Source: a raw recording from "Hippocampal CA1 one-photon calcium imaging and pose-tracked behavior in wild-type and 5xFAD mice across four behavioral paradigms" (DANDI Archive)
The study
A collection of 201 sessions from 47 mice in open-field and contextual fear tasks, for asking how CA1 cells represent place, movement, objects and context across days, genotypes and treatments (saline or the NMDA-receptor antagonist MK-801).

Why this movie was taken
It is one of many recordings, not chosen for what it shows. Wild-type mouse F30 (female, 11 months) freely explores a round 98 cm arena on day 1 of 3, with no injection that day. Dorsal CA1 is imaged through a GRIN lens with a head-mounted miniscope; GCaMP6s brightens as calcium rises. Left: fluorescence at fixed contrast. Right: local dF/F above each pixel's 30th percentile, diffuse background removed, black 0 to white +26.2%; field-wide changes show only on the left. The clip covers 0-59.43 s, starting 268 s into the session; 178 frames, each averaging 10 (about 0.34 s), so faster events are blurred. Pixels 2.47 µm. Motion-corrected by the authors; lossy compression leaves blocky texture. The mouse is not shown. Video scoring: speed 0-1 cm/s until about 44 s, 5 at 44-46 s, then 10-15; rearing 49.2-50.2 s; by the wall until 58.3 s, then middle zone.

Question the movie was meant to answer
Where and when does calcium activity occur in the CA1 field, and does it vary with the animal's locomotion or position?

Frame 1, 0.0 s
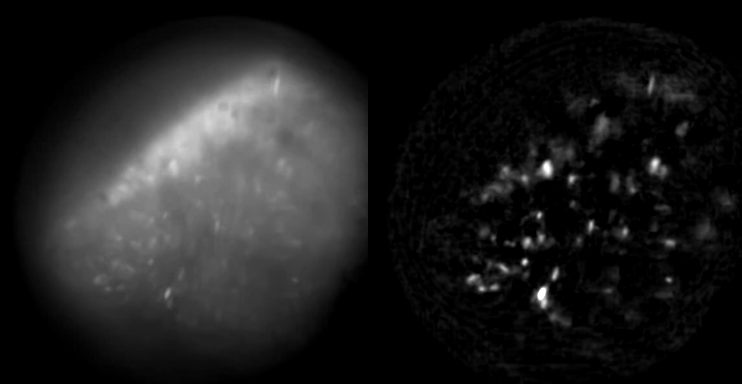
Dorsal CA1 is a sheet of pyramidal neurons driven by CA3 and entorhinal cortex and held to sparse firing by local interneurons. When a pyramidal cell fires, especially in a burst, calcium enters through voltage-gated channels, binds GCaMP6s and brightens the cell. The sensor decays over a second or more, so each flash outlasts its spikes. In other work, many of these cells fire at particular places during running, while during immobility, groups fire briefly together in sharp-wave ripples. This recording asks which cells are active as a wild-type mouse goes from stillness to walking.

The mouse is now nearly motionless, yet CA1 is not silent: a scattered minority of compact, probably somatic sources sit above their own baselines, some strongly, with dark tissue between them. Their neighbours differ, which points to cell-by-cell activity rather than a shared rise. The broad bright band along the tissue's sloping edge shows only patchy dF/F, so much of it is probably resting fluorescence from dense expression or out-of-focus tissue. The softer patches may be deeper cells or neuropil, and the thin streaks could be processes or residual brain motion. One frame cannot tell whether calcium is rising or decaying, nor show ripples.

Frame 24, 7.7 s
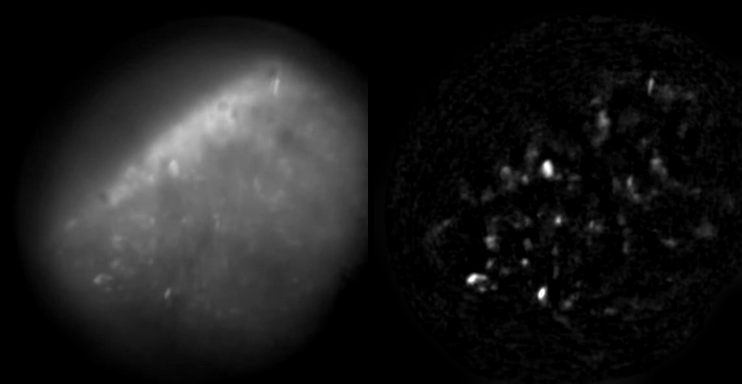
CA1 is quieting in most places while a few sources stay active, although the mouse remains nearly still. Many of the small sources lit at the start fade over several seconds, and raw fluorescence of the whole field falls by about 6% with them. The first frame therefore probably caught much of the population, and perhaps the neuropil, in the calcium decay after earlier activity. Whether ripples or prior movement drove it cannot be told here.

Against this decline, a cluster in the lower left dims by 2.7 s, then brightens sharply by 4.0 s and is still strong at 7.7 s. That fast rise and slow fall fit a burst, perhaps followed by more spikes, since GCaMP6s clears slowly. Its adjoining spots may be neighbouring cells firing together or parts of one cell. A small source beside the bright band peaks near 1.3 s, and another in the centre emerges from about 5 s.

Two compact sources stay lit throughout. In raw fluorescence the one near the band gains until about 4 s, so it is probably still firing, whereas the lower one loses about a third, so slow clearance after strong firing could explain it. Stillness alone therefore does not set each cell's activity.

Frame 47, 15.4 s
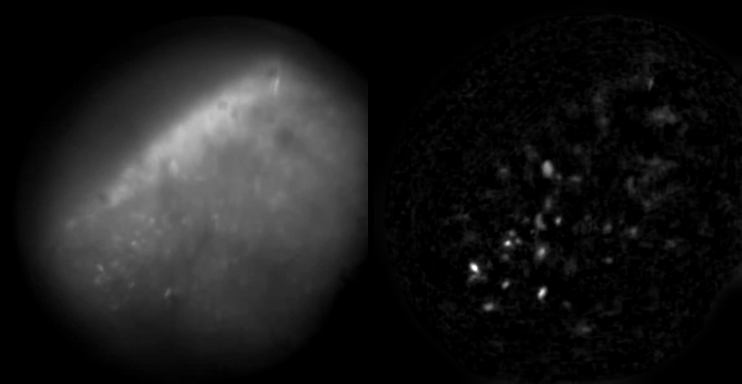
CA1 activity passes from one small set of cells to another while the mouse stays almost still. The lower-left cluster fades through 11.4 s, as expected when GCaMP6s releases calcium after a burst. By 12.8 s a separate compact source just beside it has switched on and remains bright, so this is probably a neighbouring pyramidal cell firing, not the first cell recovering.

More small sources then join in this part of the field: one by 14.1 s, and several between then and 15.4 s, also visible in raw fluorescence. Their near-coincidence suggests shared input, perhaps a sharp-wave ripple, but without electrical recording and at this time resolution that is only a guess.

The two long-lasting sources now differ. The one near the bright band fades smoothly over about 8 s, slower than a single burst should, so sparse continued firing or slow calcium clearance is likely. The lower one dims by 12.8 s and brightens again by 14.1 s, favouring repeated firing.

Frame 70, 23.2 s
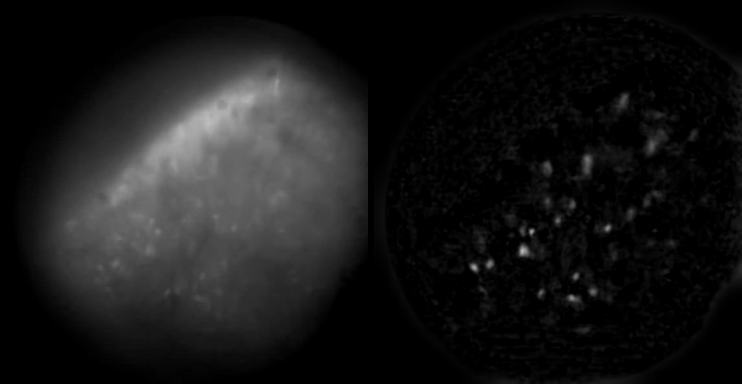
CA1 keeps handing activity between small sets of cells while the mouse stays almost still. Around the fading sources, new ones come on one after another: a compact central-left source at 15.8 s, small groups in the lower field by 18.1 s, a source right of centre by 20.1 s, an elongated one below the bright band by 21.8 s, and a strong one left of centre, lower down, at 22.2 s. These staggered onsets argue against one shared volley driving the whole sequence; separate ripples recruiting different cells, or independent firing, remain possible.

The central-left source rises within about 0.7 s, as a burst would, then takes about 6 s to halve, while some other sources in this interval halve in about 3 s. Further spikes or slower calcium clearance in that cell could account for the difference. The lower-left source active at 15.4 s dims until 21.8 s, then partly recovers as an adjacent source lights, suggesting renewed firing. Active and quiet cells lie close together, so proximity alone does not set who fires. The newer, softer sources near the band are probably deeper cells, blurred by scattering.

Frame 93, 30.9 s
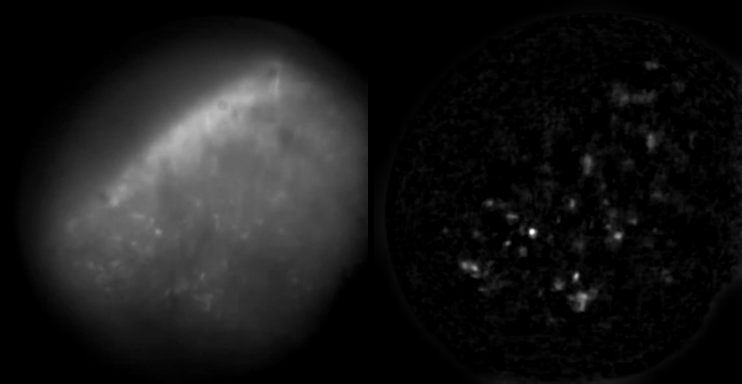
CA1 still passes activity between small sets of cells with the mouse almost motionless, and some cells fire again after an earlier burst. The strong source of 23.2 s fades over several seconds. Just beside it, the central-left source that had lit at 15.8 s and decayed most of the way jumps back at 25.9 s, also in raw fluorescence, so this is a second burst from the same cell. It then holds most of its signal to 30.9 s, where its first transient had fallen more over a similar time, so further spikes probably follow. An adjacent spot and a source right of centre brighten at the same moment, which could reflect shared input.

A central source, weakly lit before, jumps within about 0.7 s near 26.9 s and then fades over several seconds, again like a burst. The lower-left source active at 15.4 s flares again at 27.2 s, and adjoining spots join it by 28.5 s; these may be several cells or one cell with its processes. A ripple recruiting several cells could produce such overlap, though chance coincidence is possible.

The elongated source below the band holds nearly steady, suggesting sustained firing or blurred signals from several deeper cells.

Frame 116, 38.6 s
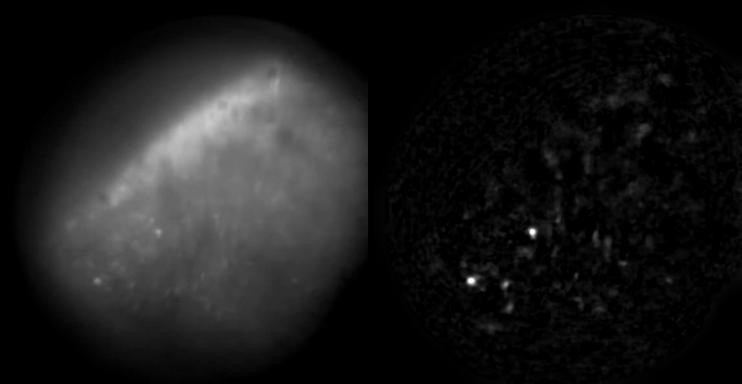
CA1 recruits several separate cells at about 31 s and then narrows to a few while the mouse stays almost still. At 31.2 s the compact source already lit nearly doubles its raw signal, and a lower-left source and the lower-field cluster step up with it. Shared input, perhaps a ripple, could start all three, though chance remains possible. The renewed rise is a third burst from the compact cell. It then fades steadily, losing about 40% of its raw signal by 38.6 s, so it is probably firing little or only sparsely.

The lower-left and lower-field sources also fade over about 5 s, and the elongated source below the band weakens. A small source near the centre comes on at 33.6 s and has largely faded by 38.6 s.

At 36.3-36.6 s two separate lower-left sources brighten sharply together, one being the cluster that fired at 4.0 s. That source stays strong, also in raw fluorescence, while its partner dims sooner. Raw fluorescence of the whole field rises by about 8% from 35.6 to 37.9 s, as scored speed goes from 0 to about 1 cm/s. A small movement or arousal could bring broad input, and neuropil could carry the wider rise, but one event cannot show this. Faint vertical streaks near the centre at 37.3 s may be processes; no sideways tissue shift accompanies them.

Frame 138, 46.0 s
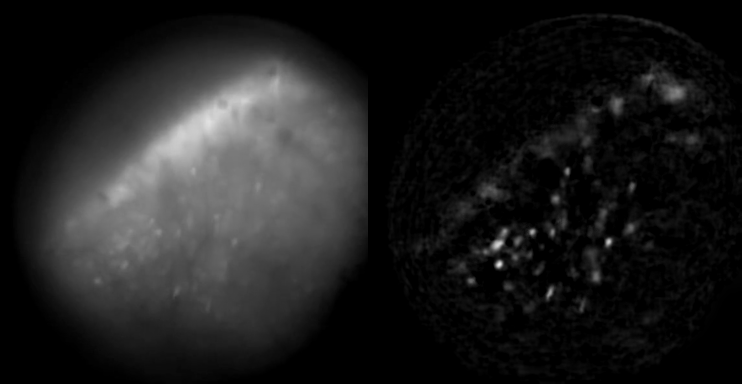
CA1 shifts from a few active cells to a broader set as the mouse goes from stillness to walking. Some recruitment precedes the scored movement: between 38.9 and 39.6 s, several sources near the long-lasting compact one brighten in quick succession, perhaps through shared input. Another appears below the band at 41.3 s, then a lower-field source by 43.0 s and one right of centre that strengthens by 44.3 s. The two sources that dominated at 38.6 s fade gradually, consistent with less firing and GCaMP6s decay. Raw fluorescence of the whole field falls over these seconds, so this early recruitment is confined to single cells.

From about 44 s, as walking begins, the whole field instead brightens together, by about 16% at 46.0 s, and the local view removes most of that. Rising input to neuropil and to many out-of-focus cells could produce it; blood-flow or focus changes are also possible. Between 45.0 and 46.0 s a lower-left group flares sharply, also in raw fluorescence, probably several neighbouring pyramidal cells. In other work, walking brings theta rhythm and place-cell firing, which could recruit such cells, but one movement onset cannot separate locomotion from position. Diffuse patches along the band rise too, partly because a proportional field-wide rise leaves a residue where tissue is brightest.

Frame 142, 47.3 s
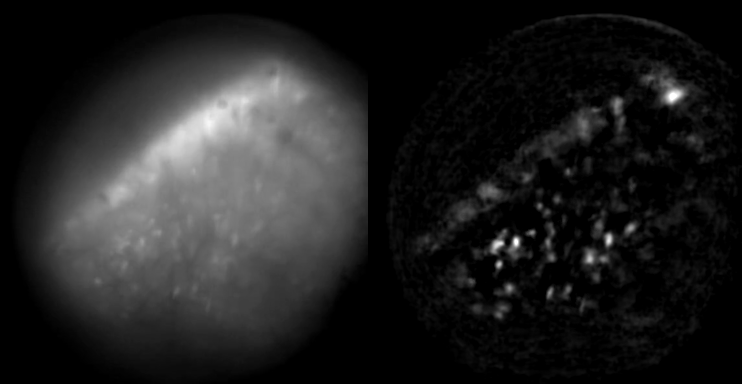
CA1 recruits more cells as the mouse speeds up to 10-15 cm/s along the wall, and the active set turns over within about a second. In the lower-left group, a neighbouring source climbs steadily from 46.0 to 47.0 s while the compact source below it dims. Right of centre, one source peaks around 46.3-46.7 s and weakens, then another below it strengthens by 47.3 s. A chain of small central sources also appears by 46.7 s, so the increase at walking onset has not been a single flare.

Staggered onsets like these fit place cells firing in turn along a path, as other work describes, but speed and position are changing together here, so neither can be assigned.

Under this local turnover, raw fluorescence of the whole field keeps climbing, to about 25% above its level just before walking. The bright band rises only in proportion to the rest, so its diffuse signal reports the shared rise as much as any local source; broad neuropil and out-of-focus activity could cause it, and a focus or blood-flow change is not excluded. The exception is the band's far end, where a broad source rises sharply by 46.3-46.7 s and stays bright, probably an out-of-focus cell or several.

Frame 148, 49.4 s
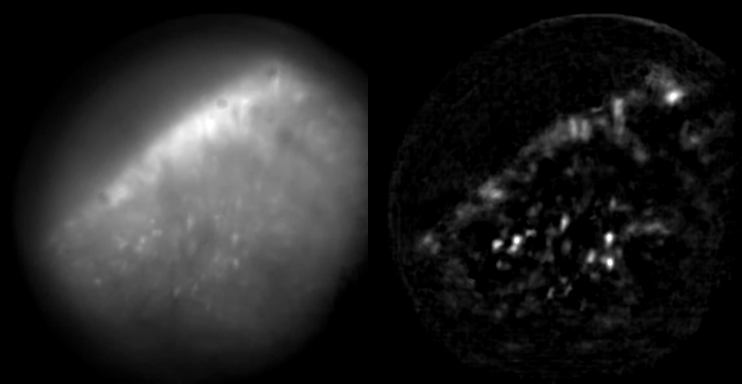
CA1 hands activity between adjacent cells while the mouse runs along the wall, and the number of lit sources holds about steady as its members change. Right of centre, one compact source stays bright throughout. Just below it, a second is strongest around 47.7-48.3 s and then fades, while its immediate neighbour climbs from 48.7 s to a strong level at 49.4 s, also in raw fluorescence. This is probably one pyramidal cell stopping as another starts, as place cells with offset fields would do, though changing drive or speed could too. A central source also emerges from 49.0 s. All these rises begin before or near the scored rear at 49.2 s, so rearing cannot have started most of them.

The central chain and lower-field sources fade, consistent with GCaMP6s decay after the burst of recruitment at walking onset. The lower-left pair persists, suggesting continued firing.

Raw fluorescence of the whole field is still rising, now about a third above its level before walking, so the shared signal grows even though no more single sources light. Paired stripes sharpen along the band and a diffuse patch grows right of centre; these may be deeper cells or neuropil, on top of the residue that the field-wide rise leaves.

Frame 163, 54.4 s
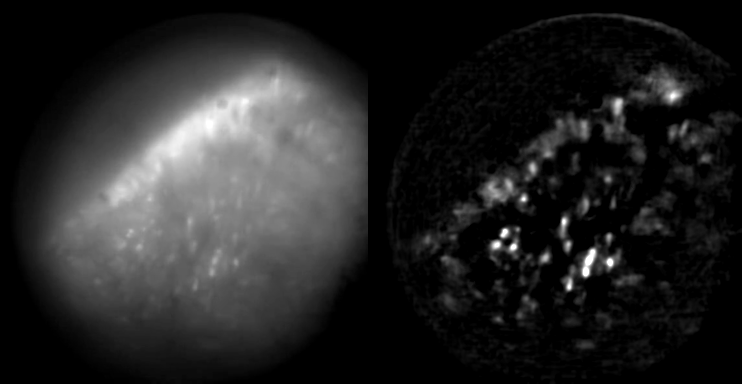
CA1 keeps passing activity between small sets of cells while the mouse travels along the wall, then recruits more, beginning about 52.4 s and most clearly at 53.4 s. Right of centre, the long-lit compact source fades gradually after 51 s. The neighbour below it peaks around 50.4-51.0 s and stays bright to 54.4 s, so it probably keeps firing. Beside it, an elongated source climbs by 52.7 s, another just below is bright by 53.7 s and a third follows by 54.4 s, also in raw fluorescence. These are probably separate pyramidal cells, though the elongated one could include a process.

The lower-left pair dims by 51 s, then one member recovers and others join by 53.7 s. That dip and recovery favours renewed firing over slow GCaMP6s decay.

Two central sources switch on together at 49.7-50.0 s, during the rear, and raw fluorescence of the whole field peaks at 50.0-50.4 s, then slips about 4% before climbing again from 53 s. The rear may have brought a brief extra drive or a small optical change; one rear cannot decide, and the central sources outlast it. Because recruitment continues well after walking began, movement onset alone does not explain it; changing position or speed could.

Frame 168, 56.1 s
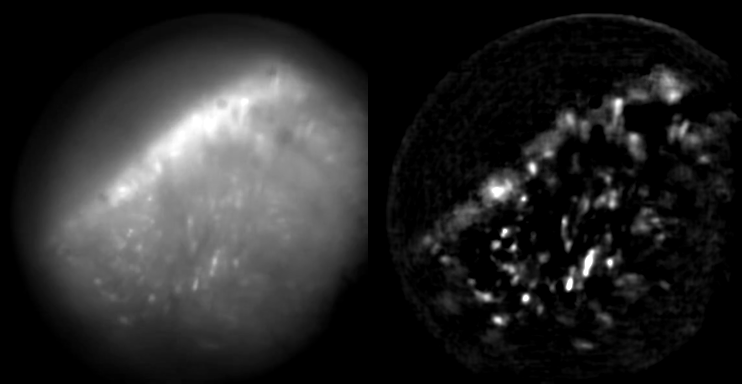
CA1 adds more cells than it loses while the mouse keeps running along the wall, with no marked scored change in speed or zone to explain it. Several lower-left sources fade over about 1.7 s, as do the central sources that came on during the rear, consistent with these cells firing less while GCaMP6s decays; one lower-left neighbour stays bright. Meanwhile two compact lower-field sources, weakly lit at 54.4 s, climb from 55.1 s and stay bright, also in raw fluorescence; they are probably other pyramidal cells beginning to fire.

Right of centre, the elongated source begins to weaken while the one below it gains strongly, as separate cells would.

At 55.7-56.1 s about a dozen scattered sites brighten within two frames, among them a small central cluster and a patch under the band, and a broad source at the band's lower end steps up. Shared input could recruit them together. Raw fluorescence of the whole field also rises about 5% over this interval, so a broad increase runs beneath the local events, but the fading of other sources shows it does not lift every cell. The source at the band's end brightens more than the tissue around it, so it probably includes deeper, scattered cells. Turnover at steady running fits position-linked firing, but one pass cannot show it.

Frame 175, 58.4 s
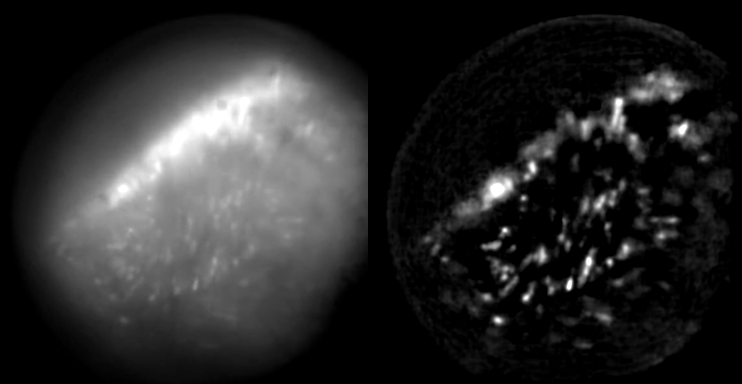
CA1 keeps about the same number of cells active but changes some of its members as the mouse runs along the wall and approaches the middle zone. Right of centre, the elongated source and its compact neighbour fade gradually over about 2 s while the one below declines less, so these adjacent sources behave independently, as separate cells would. A slanted lower-left source appears by 56.7 s and a small cluster in the lower field by 57.1 s. By 57.8-58.1 s, one source beside the elongated pair and another beneath the band's far end also rise.

Most of this recruitment precedes the scored zone crossing at 58.3 s, so the crossing cannot have triggered it; gradual change in position or heading could contribute. The broad source at the band's lower end dips by 57.8 s, then rises above its earlier level. Raw fluorescence of the whole field dips and recovers in the same frames, so the dip may be partly optical, although the later gain exceeds the field's and suggests renewed activity in deeper cells. Many small streaks, horizontal at the sides and slanted centrally, are also visible; no sideways tissue shift larger than about 1 µm appears at this moment, but a focus change could still contribute.

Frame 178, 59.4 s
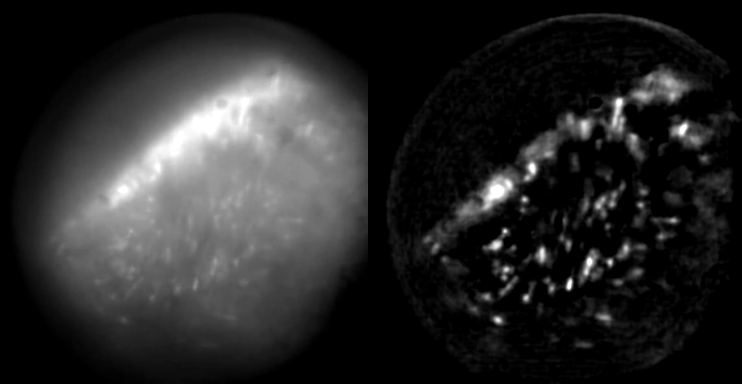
CA1 largely keeps the same cells active as the mouse leaves the wall zone, with no burst of new recruitment in the second after the scored crossing at 58.3 s. The clearest rise is a small lower-left source, which strengthens and becomes more compact by 59.1 s and stays up at 59.4 s, probably a pyramidal cell firing again. Weak patches in the lower field fade, while the bright source right of centre weakens only slightly, so firing there probably continues or has just slowed. The broad source at the band's lower end stays strong and its surrounding glow extends a little, consistent with scattered signal from deeper cells or neuropil.

Most of the small streaks persist in place, so a brief jolt is unlikely, but a lasting focus shift remains possible. Across the clip, the active set changed during both stillness and running. From walking onset it widened in stages for about 12 s, while raw fluorescence of the whole field rose by almost half. Locomotion therefore coincides with a broad rise as well as with changes in single cells, but with one bout and no repeated visits, locomotion and position cannot be separated.

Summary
CA1 pyramidal cells fire sparsely, shaped by CA3 and entorhinal input and local inhibition; GCaMP6s reports their calcium, rising quickly after a burst and decaying over seconds. The mouse was almost still until about 44 s, yet CA1 stayed active. Scattered sources lit at 0 s mostly faded by 7.7 s, while the whole field dimmed, by about 15% to 23 s. Small sets then came on in staggered fashion, and some cells fired again: one compact source jumped at 15.8, 25.9 and 31.2 s, decaying after each jump.

Several sources brightened in succession at 38.9-39.6 s, before scored walking. From about 44 s, as the mouse walked and then ran, raw fluorescence of the whole field rose together, by almost half at 58-59 s. On top of this, a lower-left group flared (45.0-46.0 s), neighbouring sources handed activity over (48.3-49.4 s), and further sets joined at 53.4 s and 55.7-56.1 s. Sources lit away from the band grew from about 13 at 45 s to over 40 by 56 s.

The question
The movie answers this partly. Activity is scattered, cell by cell, and present in both stillness (0.0, 23.2 s) and running (46.0, 54.4, 59.4 s), with active and quiet tissue side by side. It does vary with locomotion in this clip: the field-wide signal follows scored speed closely (r about 0.9 over 2 s steps), and more sources light during running. In two other wild-type mice from the same arena, field fluorescence also rose by about 30-40% in running bouts. In one of them it rose by about 13% at the start of a rear without walking, so walking is not the only correlate. The many sources lit at 0 s, also near stillness, may be left from earlier movement. Turnover at steady running (54.4-56.1 s) would fit place-related firing but does not show it. One movement bout, no repeated visits and possible focus change mean locomotion, position and time cannot be separated.

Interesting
1. Several sources brighten within about a second at 38.9-39.6 s, some 4 s before scored walking, while the field-wide signal is falling. This could be a ripple, arousal or preparation to move, or chance. Confidence is low. Aligning activity to many movement onsets, with field potential and pupil recordings, would test it.

2. One compact source jumps at 15.8, 25.9 and 31.2 s, with a slow fall after each jump. A pyramidal cell may burst repeatedly during immobility, as a place cell might at the resting spot; in head-fixed mice, CA1 place cells go on encoding location during immobility (PMC13400744). I am fairly confident of repeated firing, not of cell type. Tests are spike inference, repeated rests at different spots, and interneuron labelling.

3. The whole field brightens by almost half during walking and running. The band rises only in proportion, except at its lower end, which gains more; part of the band's dF/F is what a proportional rise leaves in the brightest tissue. Neuropil and many out-of-focus cells could be receiving more input. Blood flow could contribute, but in mouse cortex under two-photon imaging an activity-independent label changed by only about 1% at locomotion onset (PMC12119086), so it would need a much larger effect here. A rigid sideways shift of the size seen does not reproduce the signal; a focus change is not excluded. Confidence in a neural cause is moderate. Calcium-independent reference imaging and two-photon imaging at matched depths would separate these.

